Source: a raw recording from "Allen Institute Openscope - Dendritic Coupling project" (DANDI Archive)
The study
The authors image calcium in layer 2/3 or layer 5 pyramidal neurons of awake, head-fixed mice viewing Gabor-patch sequences or natural movies, first habitual, later with violations, to ask whether coupling between apical dendrites and cell bodies depends on how well visual input matches predictions.

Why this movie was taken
It is one recording of many in this collection, not chosen for what it shows. Female mouse 647715 (Rbp4-Cre;Camk2a-tTA;Ai93, 159 days), primary visual cortex, GCaMP6f in layer 5 pyramidal neurons (brighter when calcium rises), free to run on a wheel. Left: nominal depth 7 µm, aimed at apical dendrites. Right: 328 µm, aimed at cell bodies. Both planes were recorded together at 9.5 Hz; a bright cell may ghost at the same spot in the other panel. 160 frames, 0 to 50.12 s, each averaging 3 raw frames; motion-corrected and denoised by the authors; contrast set separately per panel, gamma 0.7. Scale not recorded. Movies: 'worms' forward 0.7-9.8 s; 'Touch of Evil' forward then reversed 10.8-19.8 s, forward 20.8-29.8 s; 'flower' forward then reversed 30.8-39.8 s; 'worms' forward then reversed 40.8-49.8 s; 1 s blanks between. Mean running speed was near 0 until about 35 s, then up to 20 cm/s, falling to 5 by the end.

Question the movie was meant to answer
How does activity in each plane vary over time, and does it relate to the movies, their reversals or running?

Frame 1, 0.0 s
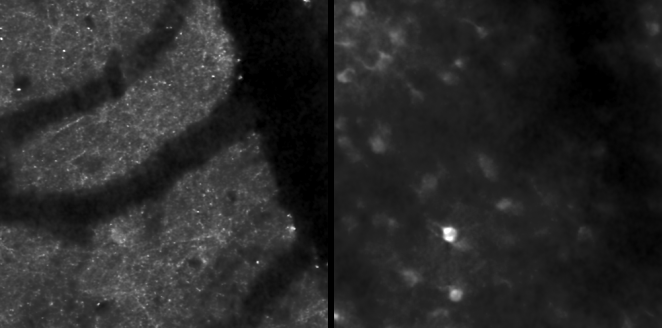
The tissue is primary visual cortex, and the labelled cells are layer 5 pyramidal neurons, each with a deep cell body and an apical dendrite that climbs to a branching tuft near the pia. In such cells, visual drive reaches mainly the basal and perisomatic dendrites, while the tuft receives much feedback from higher areas. Back-propagating spikes and dendritic calcium spikes can link the two compartments. GCaMP6f reports the calcium that enters with this activity, so filming both depths asks whether tuft and soma rise together, and whether reversed movies or running change that.

At this moment the mouse is nearly still and the first movie has not begun. Near the surface, tuft branches and probable spines form a dense mesh of fine threads and points, interrupted by unlabelled, light-absorbing surface vessels. Deeper, scattered somata, some with dendrite stubs, are mostly dim, as expected at low calcium; the side beneath the largest vessel is darkest, probably shadowed. One soma far outshines the rest and may be firing, or may simply hold more indicator, which one frame cannot decide. The soft patch at its matching position among the tufts is probably its ghost, not dendritic activity.

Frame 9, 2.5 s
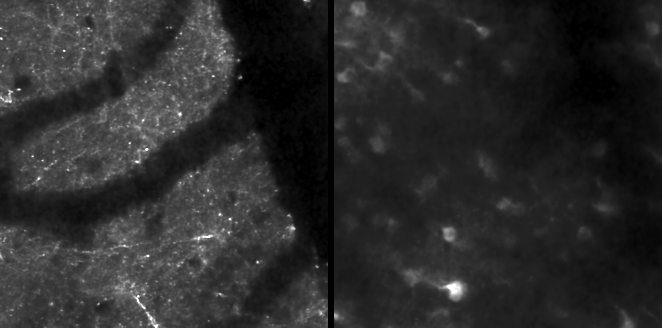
Activity passes from one layer 5 neuron to others. The soma that stood out at the start fades steadily over about 1.5 s, as GCaMP6f does once firing stops and calcium is cleared. This settles the earlier doubt: it was active, not just rich in indicator. The patch above it fades too, supporting a ghost. A soma at the far edge and a short upper tuft branch brighten together at 1.6 s. A nearby, previously quiet soma then rises sharply by about 2.2 s with its proximal process, which belongs to one of two touching bodies; this is probably a burst of spikes that also spread into the dendrite. Another soma, with a dendrite, begins to brighten at 2.5 s.

Among the tufts, a few branches light along stretches of their length from 1.6 s. More join by 2.2 s, and the response is broader still at 2.5 s, suggesting branch-wide calcium entry rather than input to single spines. One lower branch lies near the bursting soma's matching position and rises with it at 2.2 s, but is thin and sharp, so is unlikely to be its ghost. It could be that cell's tuft, though no trunk connects them here. The first movie began at 0.7 s, but most cells stay quiet, so a visual cause is unproven.

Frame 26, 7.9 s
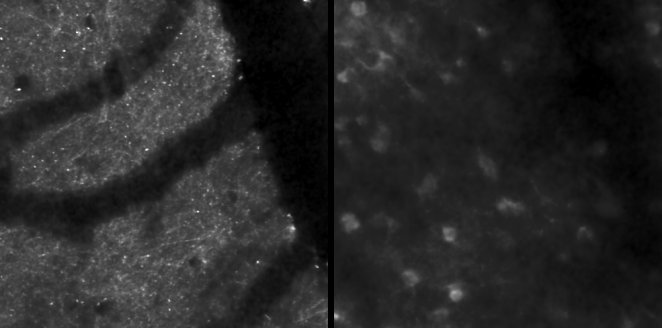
The tuft response peaks as another layer 5 neuron bursts, then falls nearly silent while somata keep firing in turn. At 2.8 s the soma with a dendrite flares, the lower soma is still bright, and short stretches between and below the vessels join the branches already lit. This could be the newly active cell's tuft, although several cells are active at once. Most branches are dark by 3.2-3.5 s.

A more central neuron with a short dendrite peaks at 3.5 s, and a far-side soma at 4.1 s, neither with a branch-wide tuft response. At 5.0-5.4 s another distant soma brightens as a small row of beaded spots and short stretches lights between the vessels. This is weak, but its timing makes that cell a candidate owner. After a lull, a different soma peaks at 7.6 s and is already dimming at 7.9 s with the tuft quiet. Each somatic signal has largely faded by the next second or so, suggesting brief bursts.

Cells without a tuft response may have fired too little to drive calcium there, or their tufts may lie outside this thin plane or beneath vessels. Staggered firing during one continuous movie could reflect each cell's preferred features, but a single pass cannot separate that from spontaneous activity.

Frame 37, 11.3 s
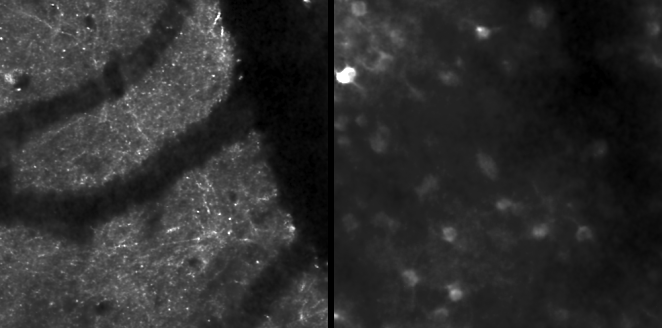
The tuft becomes active across much of the field, roughly half a second after the second movie begins at 10.8 s. Until then the somata keep taking brief turns: one peaks at about 9.1-9.5 s, another with a dendrite brightens at 9.5 s, and a third is bright by 10.7 s, too near the end of the blank to credit to the new movie.

By 11.3 s, a soma at the edge of the deep plane flares together with its process, probably a strong spike burst, while another soma brightens more modestly. Stretches of branch and many points light up in several tuft regions separated by vessels, suggesting calcium entry along whole branches. This could be the spreading tuft of one bursting neuron, or inputs and dendritic spikes in several, including cells outside the field. The soft patch matching the edge soma is probably its ghost; the sharp, distant branches are not.

The mouse is nearly still, so running is an unlikely cause. Movie onset is plausible, but one occurrence could be chance.

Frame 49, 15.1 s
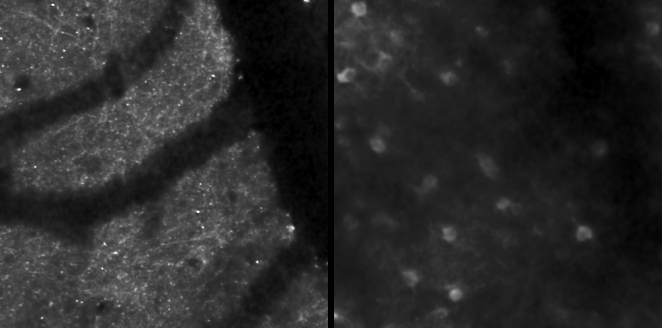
The broad tuft activity proves to be two successive events, as different layer 5 neurons take over. The beaded stretches beside the large vessel peak at 11.7 s. From 12.0 s a second set replaces them: a long branch in the upper tuft region and several between the vessels, peaking together at 12.3 s and nearly dark by 12.9 s. The edge cell dims over this time and resolves into a bright body against a ring-like one, so it may be two touching neurons.

A corner soma flares from 12.0 to beyond 12.9 s, and part of the long branch runs beside its matching position. However, a far-side soma rises and falls with the whole set, also peaking at 12.3 s, so it fits better as the owner. Another soma flares at 12.6 s, and a hooked branch lights with it and peaks at 12.9 s, making it a candidate. Two more somata brighten weakly by 13.2 s.

At 14.2 s a soma with a process flares in the same sample as parallel threads between the vessels and a stretch beyond them. All are sharp and far from its matching position, so they may be its tuft, filled by a burst or dendritic calcium spike. The threads are dark by 14.8 s, while the soma fades more slowly.

The tuft's decline while the second movie continues would fit an onset response, but does not prove one. If reversal comes halfway, it has not yet occurred.

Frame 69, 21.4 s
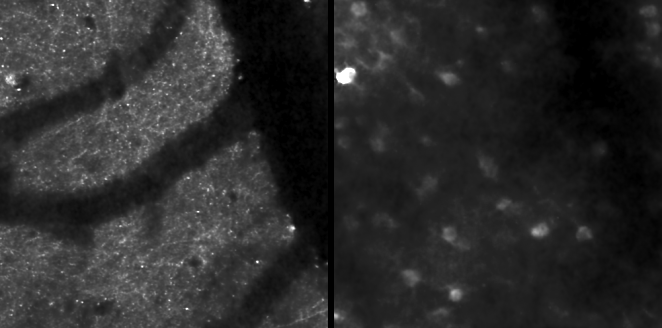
A layer 5 neuron repeats its pairing with the same tuft branches. The soma with a process that flared at 14.2 s flares again at 18.6-18.9 s, and the same parallel threads between the vessels and the same stretch beyond them light with it. A chance overlap of unrelated cells is now less likely, so these are probably its tuft, although no trunk is traceable. A corner branch that was dark at 14.2 s also lights at 18.6 s and outlasts the threads, so it may belong to another cell, perhaps one that brightens at 18.9 s.

The edge pair bursts repeatedly, bright at 16.1, 19.2 and 21.4 s, with little tuft response beyond its probable ghost. Its ring-like member changes less, so mainly one cell probably fires. It also flared at 11.3 s, about half a second into this clip, and 21.4 s is a similar point in the repeat. If reversal retraces the footage, those images also returned near 19.3 s, so it may prefer them, although the 16.1 s burst needs another explanation.

Two other somata, one with its dendrite, flare at 17.0 s with the tuft quiet. From 19.5 to 20.2 s, branches at the upper margin light as a corner soma rises, beginning before the blank. Another soma peaks at 20.2 s and a third brightens from 20.5 s.

The absence of a broad tuft response at 21.4 s weakens the movie-onset explanation.

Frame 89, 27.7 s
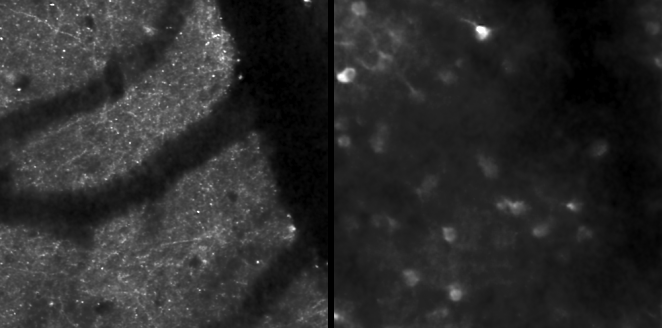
Layer 5 somata fire more together at 26.8-27.7 s, while the tuft responds only modestly. The edge pair, which brightened at 23.6 s, peaks again at 26.8 s. A central soma and its process, active at 24.6 s, and two edge cells brighten by 27.1 s. A soma with a process, dim at 26.8 s, flares from 27.1 s and stays intense, and a few sharp stretches light in the upper tuft region, most clearly at 27.4 s. They lie away from the soft patch that is probably that soma's ghost, so they may be its tuft. They are far fewer than the branches lit at 12.3 or 18.6 s, and other active cells could own them.

Strong somatic firing thus does not guarantee a broad tuft event in this plane. The far-side soma makes a similar point: it was active with many branches at 12.3 s, but rises more weakly at 24.0 s with none lit. A larger burst may be needed to carry calcium into the tuft. Conversely, at 25.5-25.8 s a small lower tuft stretch lights without a clear matching somatic flare.

The edge pair's recurrent bursts now look less tied to one image, though several preferred images remain possible. The mouse is nearly still and the footage plays forward throughout, so neither running nor reversal explains these events.

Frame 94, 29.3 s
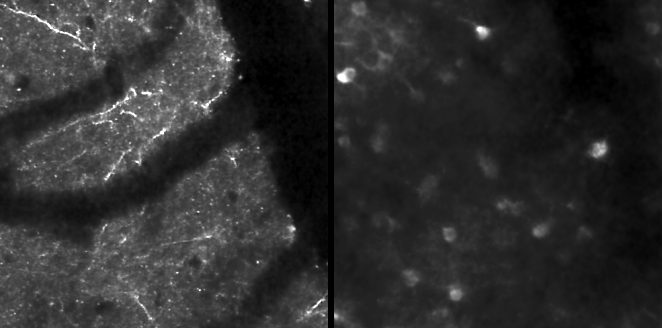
The tuft now produces its broadest activity so far, and it is largely a repeat: the long upper branch and the branches between the vessels that lit at 12.3 s fill again. They begin to brighten at 29.0 s, are intense by 29.3 s, and include stretches not obvious before. The far-side soma, which peaked with this set at 12.3 s, again rises slightly at 29.0 s and strongly by 29.3 s. The repetition makes it the probable owner, its tuft filled by a dendritic calcium spike or back-propagating burst, although no trunk connects them and sampling is too coarse to say which led. Its weaker bursts at 4.1 and 24.0 s left these branches dark.

One lower branch follows a different course, appearing at 28.7 s, peaking at 29.0 s and then dimming. It is where a branch lit with the lower soma and its process at 2.2-2.5 s, but that soma is now quiet. The branch therefore belongs to another cell, or calcium entered it locally.

Another soma peaks at 28.4-28.7 s, and the edge pair brightens again.

The clip is still running forward and the mouse is nearly still, so neither reversal nor running is needed for strong tuft activity.

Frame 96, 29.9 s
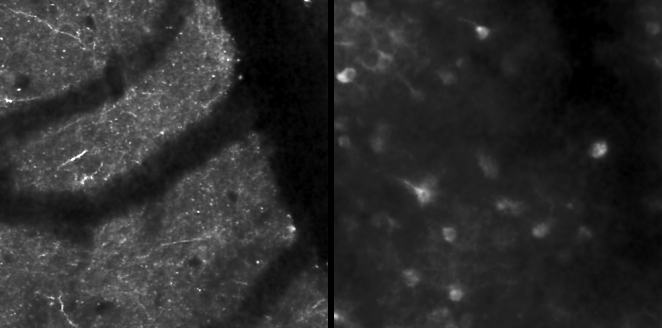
The tuft hands over from one set of branches to another, as a different layer 5 neuron fires. The branches lit at 29.3 s dim together, slightly at 29.6 s and mostly by 29.9 s. They have now risen and faded as a group twice, at 12.3 and 29.3 s, so they look like a single cell's tuft. The far-side soma, their probable owner, dims more slowly, perhaps because thin dendrites clear calcium faster than a large cell body, or because it still fires.

By 29.9 s, a more central soma that was faint at 29.6 s flares with its process, probably a spike burst. In the same sample, two short branches light up close to its matching position, with others farther off, including one along the upper vessel and one low in the field. They are sharp and offset, so not its ghost, and may belong to its tuft, making this one of the closer soma-tuft pairings so far. No trunk confirms it, and this is a single event.

The clip ended at about 29.8 s, too close to this burst to credit the screen going blank.

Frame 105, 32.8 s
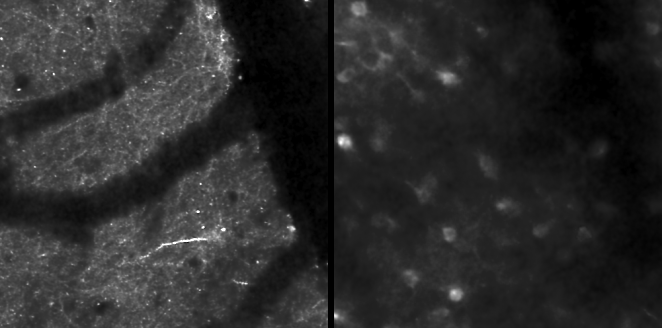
Separate bursts pass between layer 5 neurons, each with its own set of tuft branches. The soma that flared at 29.9 s stays bright with its process at 30.3 s, and the two short branches near its matching position stay lit too. The branches have largely faded by 30.9 s, with the soma close behind, so this shared time course strengthens the proposed pairing.

After the third movie begins at 30.8 s, an edge soma starts to rise at 31.2 s with a branch at the upper margin of the tuft. By 31.5 s that soma is intense, the branch is filled along its length, and a corner soma flares as well. The branch fades by 32.2 s. The edge soma is the likelier owner because it began to rise with the branch, before the corner cell. The corner cell also flared strongly at 12.0-12.9 s without lighting this branch. The edge soma stays bright after the branch goes dark, which fits slower somatic clearance or continued firing that no longer reaches the tuft. Another soma peaks around 32.2 s.

At 32.8 s, a new soma flares as a long, previously faint tuft branch and a shorter one light up, far from its matching position. Ownership is unproven. Limited responses after onset could reflect image preference; the mouse is still nearly motionless.

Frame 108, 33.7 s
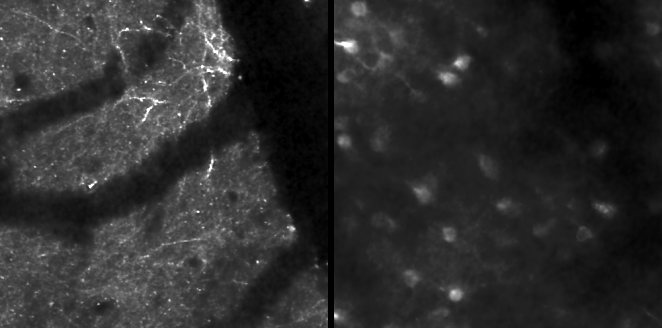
Several layer 5 neurons now fire close together, and the tuft fills with calcium across a wide area. The long lower branch stays bright at 33.1 s and has mostly faded by 33.4 s. The upper soma that rose with it at 32.8 s peaks at 33.1 s, a better match than the edge soma, which had been bright since 31.5 s.

By 33.4 s, the upper soma's immediate neighbour flares, as does another edge soma with its process. In the same sample, branches on several sides of the vessels begin to brighten, and by 33.7 s they are intense. This shared rise suggests one tuft engaged by a dendritic calcium spike or back-propagating burst, but with so many somata active, several tufts may contribute. The neighbour and the edge cell rise with these branches and are near their plateau at 33.4 s, so either is a candidate. A far soma keeps brightening to 33.7 s alongside them. A central soma with its process is also rising, but its burst at 29.9-30.3 s lit a different set, so it is less likely.

The mouse is nearly still and, if reversal comes halfway, the clip is still playing forward, so neither is a likely trigger.

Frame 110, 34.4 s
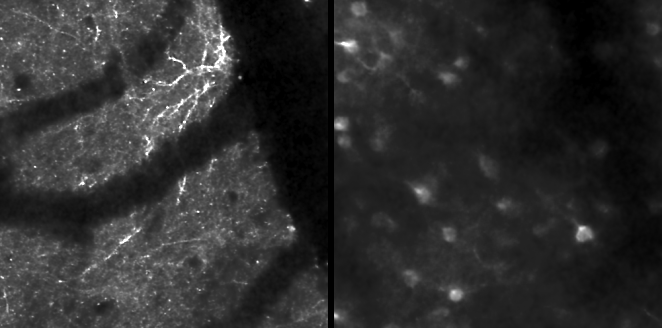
The tuft passes activity through several sets of branches within a second, while different layer 5 neurons take over below. The forked branch between the vessels and the short stretch across the large vessel dim from 34.0 s and have largely faded by 34.4 s. A branching set near the upper end of this territory brightens at 34.0 s and is intense by 34.4 s. Parallel threads and a longer branch beyond the vessel join one sample later.

Those threads are the ones that lit at 14.2 and 18.6 s, and the same ring-like soma with its process flares with them by 34.4 s. This third pairing makes that cell their probable owner. The branching set stayed dark on both earlier occasions and now leads the threads slightly, so it probably belongs to another cell. An edge soma that rises at 34.0 s and is bright by 34.4 s is a candidate.

The central soma peaks at 34.0 s, as a branch along the upper vessel that accompanied its burst at 29.9 s lights again, so that small pairing also repeats. The upper pair and the far soma dim with the first set and remain possible owners of it. The sets overlap in territory but follow separate courses, as interleaved tufts of different cells would.

This comes before both the expected reversal and running.

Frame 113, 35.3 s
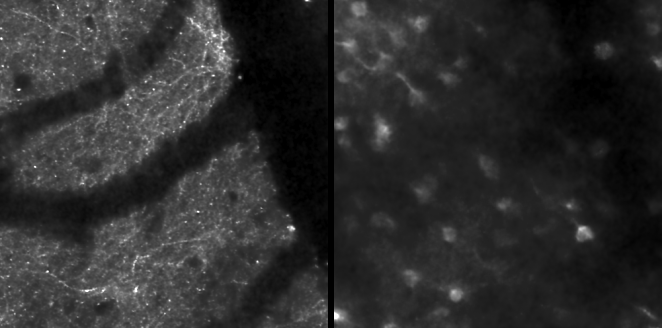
The second tuft event ends and activity passes to other layer 5 neurons. The branching set, the parallel threads and the longer branch beyond the vessel stay bright at 34.7 s, then mostly fade together by 35.0 s. Their shared fall does not make them one tuft, because the threads had lit without the branching set at 14.2 and 18.6 s. The ring-like soma peaks at 34.7 s and is still bright at 35.3 s, as expected of slower somatic clearance. The edge soma follows the branching set's rise but holds through 35.0 s, so it remains only a candidate owner of that set.

As these sets fade, a fresh stretch is left bright at the upper end of the region between the vessels at 35.0 s, as a soma already rising at 34.7 s peaks. By 35.3 s a different lower branch fills with calcium, probably in another tuft. Several somata also rise, including one with a long process and one near the corner.

This last group coincides with the expected reversal, which could contribute. Running is an unlikely cause, since mean speed stays near 1 cm/s until 37.5 s. Similar handovers occurred earlier in forward footage, and one sample cannot establish an effect of reversal.

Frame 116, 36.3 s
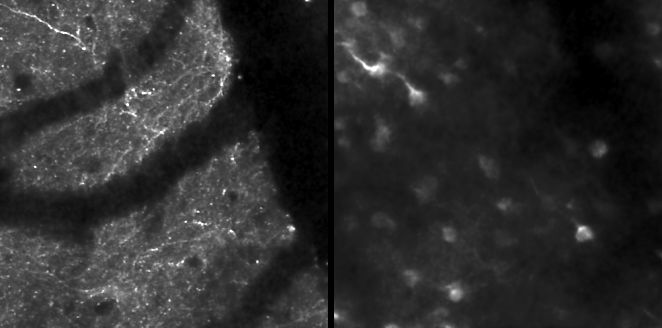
Two neighbouring layer 5 neurons burst in succession, followed by a widespread tuft event that probably belongs to neither. The soma with the long process flares at 35.6 s and stays bright. The tuft then shows only the lower branch lit since 35.3 s, fading by 36.3 s, and a weak return of the parallel threads as the ring-like soma brightens a second time. Calcium entry into the proximal dendrite thus need not come with a broad tuft event, at least in the branches this plane samples.

The neighbour's curved process brightens at 35.9 s, ahead of a clear somatic rise, and both are intense by 36.3 s. Thin dendrites gain calcium concentration faster than somata, so this order does not prove dendritic initiation.

By 36.3 s the long upper branch and the branches between the vessels light sharply. They are the set that filled at 12.3 and 29.3 s, when the curved-process cell was quiet and the far-side soma fired. That soma is rising again now, so it remains the probable owner even though the long branch runs near the curved cell's matching position. Short stretches beyond the large vessel that were dark on those occasions peak at 36.3 s and may instead belong to the curved-process cell.

Reversal is expected to have begun, but mean speed is still near 1 cm/s; a repeat of a set seen in forward footage does not point to either.

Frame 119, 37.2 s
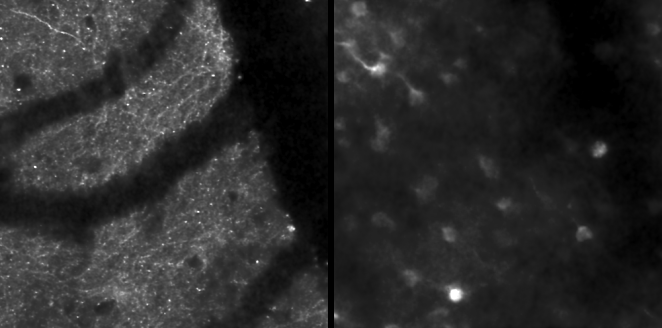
The widespread tuft event runs its course in about a second, and its time course matches the far-side layer 5 neuron. The long branch and the branches between the vessels peak together at 36.6 s, dim by 36.9 s and have mostly faded by 37.2 s. The far-side soma peaks at 36.6 s and then dims slowly. This is the third time that cell and this branch set have flared together, after 12.3 and 29.3 s, which is stronger evidence for one neuron's tuft than any single coincidence, though no trunk is traceable.

The neuron with the curved process is bright from 36.3 to 36.9 s, so timing alone would fit here, but it was silent on the two earlier occasions. The short stretches beyond the large vessel have already halved by 36.6 s, ahead of the main set, so they may be its tuft or another cell's.

Meanwhile a round lower soma keeps brightening to about 36.9 s and is still intense at 37.2 s. The tuft is quieting by then, so strong somatic calcium again comes without matching tuft activity in the sampled plane.

Mean speed remains near 1 cm/s. Activity stays sparse and staggered, and neither plane shows a general rise.

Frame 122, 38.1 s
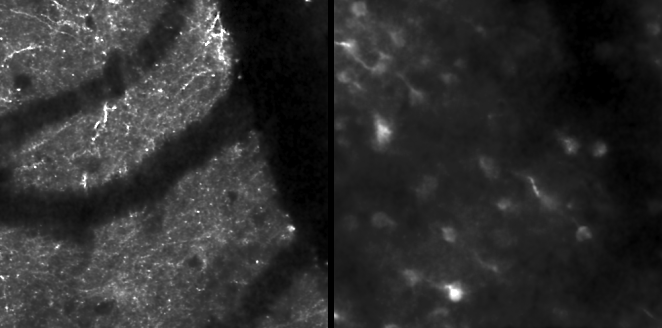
Another broad tuft event begins after a brief lull, as several layer 5 neurons fire. At 37.5 s the tuft is still quiet. By 37.8 s two short branches beside the vessels, a branch in the upper tuft region and the upper end of the territory between vessels fill with calcium. All are intense by 38.1 s, joined by further threads, so one or more tufts are probably engaged by dendritic calcium spikes or back-propagating bursts.

One soma rises slightly at 37.8 s and flares by 38.1 s, and the short branches lie offset from its matching position. However, it flared almost as strongly at 35.0 s without lighting them, so it is a weak candidate. A far-side soma, neighbour of the earlier far-side cell, brightens modestly from 37.8 s and peaks at 38.1 s with the branches, fitting them better. A deep dendrite that lights at 38.1 s, with only a faint body nearby, is another candidate. Ownership cannot be settled from one event.

The round lower soma dims. At 38.1 s the body touching it brightens together with the process seen at 2.2 s, so this is a burst in a neighbour, not a second burst in the same cell.

Running is probably starting and overlaps with expected reversed playback, so neither can be singled out.

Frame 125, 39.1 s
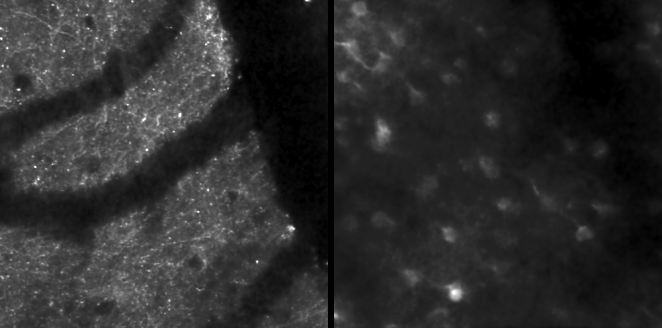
The broad tuft event ends in about a second, and its branches fall in two phases that suggest more than one tuft took part. The short branches beside the vessels and the upper-region branch are already dimming at 38.5 s and are nearly gone by 38.8 s. Branches at the upper end of the territory between vessels last longer: a thin one peaks at 38.5 s, and a forked stretch is still bright at 38.8 s. The deep dendrite also holds through 38.5 s before dimming, making its cell a plausible owner of these later branches, though no connection is visible.

The soma that flared at 38.1 s fades more slowly, as somatic calcium usually does. The lower somata and the far-side soma dim too.

By 38.8 s a previously faint soma brightens, and at 39.1 s a few sharp spots and short stretches light between the vessels near its matching position. Similar spots lit at 5.0-5.4 s and weakly at 33.7 s, when this soma was quiet and a distant soma was active. That distant soma shows a faint rise just after, so the spots may be its tuft rather than the nearer cell's. Activity thus keeps changing hands during running and expected reversal, without a sustained rise in either plane.

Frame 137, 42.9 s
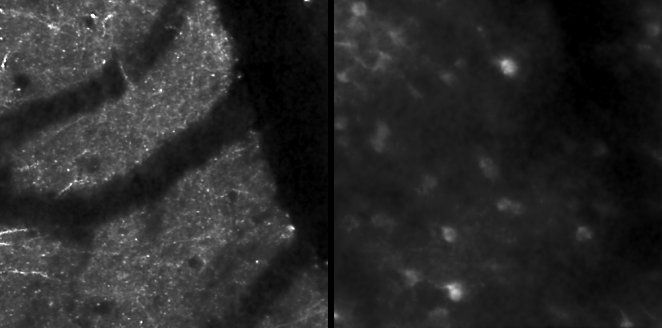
Layer 5 neurons repeat earlier pairings on either side of a lull. At 39.7 s the ring-like soma and its thin dendrite flare, and the parallel threads between the vessels and the stretch beyond them light for the fourth time, after 14.2, 18.6 and 34.4 s. That cell is therefore very probably their owner. Two edge cells (one with its process) and a lower-left soma flare as well. The branches have nearly faded by 40.0 s; the somata dim more slowly.

The lull spans the blank and continues at 41.0 s, just after the fourth movie starts, although a corner dendrite and a small lower stretch are lit at 40.3 s. At 41.6 s a far-edge soma brightens with the short upper branch that lit with it at 1.6 s. The process-bearing lower cell rises too and peaks at 41.9 s with the low tuft branch it shared at 2.2-2.5 s. Both earlier events came in the first seconds of the same 'worms' footage, so these cells may respond to its images, though the second pair comes about 0.6 s earlier relative to onset this time. Other branches between the vessels fill at 42.2 s. By 42.6-42.9 s widely spaced upper and lower branches take over, while an upper soma, rising since 41.9 s, becomes intense and is a candidate owner of some.

The lull coincides with some of the fastest running, which argues that running alone does not sustain tuft activity.

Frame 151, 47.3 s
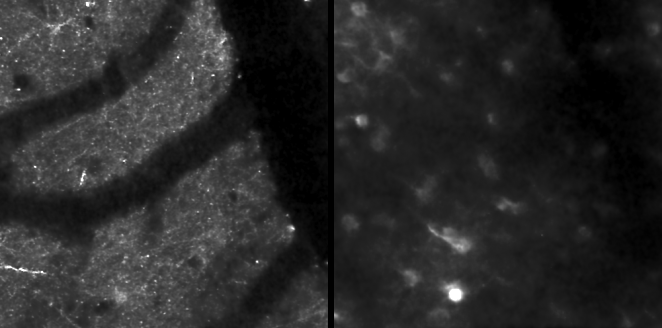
The layer 5 network passes through another lull before a moderate burst recruits tuft and somata together. The branches lit at 42.9 s have faded by 43.5 s, while the upper soma stays intense, so its pairing with them rests only on slower somatic clearance. An edge soma flares at 43.8-44.1 s with the tuft quiet. By 44.4 s the central soma and its process flare, and the branch along the upper vessel lights. It also lit with this soma at 29.9 and 34.0 s, so it is probably part of its tuft. At 45.1 s a few spots between the vessels return as a distant soma brightens, the same pairing as at 5.4 s and at a similar point in the same footage.

Both compartments are quieter at 45.7 s, just after reversal is expected, giving no sign of an immediate network-wide response. At 46.7 s a process brightens together with its soma, a different cell from the curved-process neuron at 35.9 s. By 47.0-47.3 s that cell, the round lower soma (most strongly) and a soma near the opposite edge are active as sharp branches light up in several regions.

A lower branch now lit runs beside one that was lit at 42.9 s, but is not the same branch. None of the active somata has a repeated pairing with it, so its owner is unknown. The soft patch above the round lower soma is probably its ghost.

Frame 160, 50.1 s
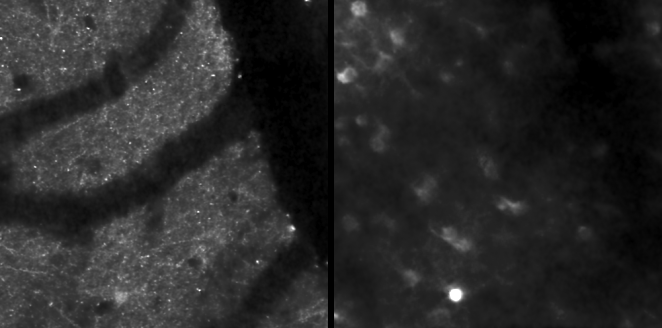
The layer 5 network ends the recording with brief bursts passing between cells and only loose agreement between tuft and soma in these planes. The lower tuft branch lit at 47.3 s decays unusually slowly: it is still bright at 48.2 s and fades only by 48.5-48.9 s. Most branches here lose their signal within two or three samples, so repeated spiking or a prolonged dendritic event probably sustained it. The round lower soma also stays bright, but when it brightens further at 48.9-49.2 s the branch stays dark, which argues against that cell as owner.

At 48.2 s two other branches light nearby as a soma that flared at 35.0 and 38.1 s rises again. Those branches were dark on the earlier occasions, so the pairing has no repeat to support it. The upper end of the territory between vessels fills at 48.5-48.9 s and fades by 49.5 s.

Two upper somata then flare by 49.8 s and the edge pair at 50.1 s, with the tuft quiet. The clip ends at about 49.8 s, too close to assign cause. Tuft activity was greatest at about 29-39 s, beginning before running and declining while the mouse ran fastest. Single passes cannot separate running, reversal and image content.

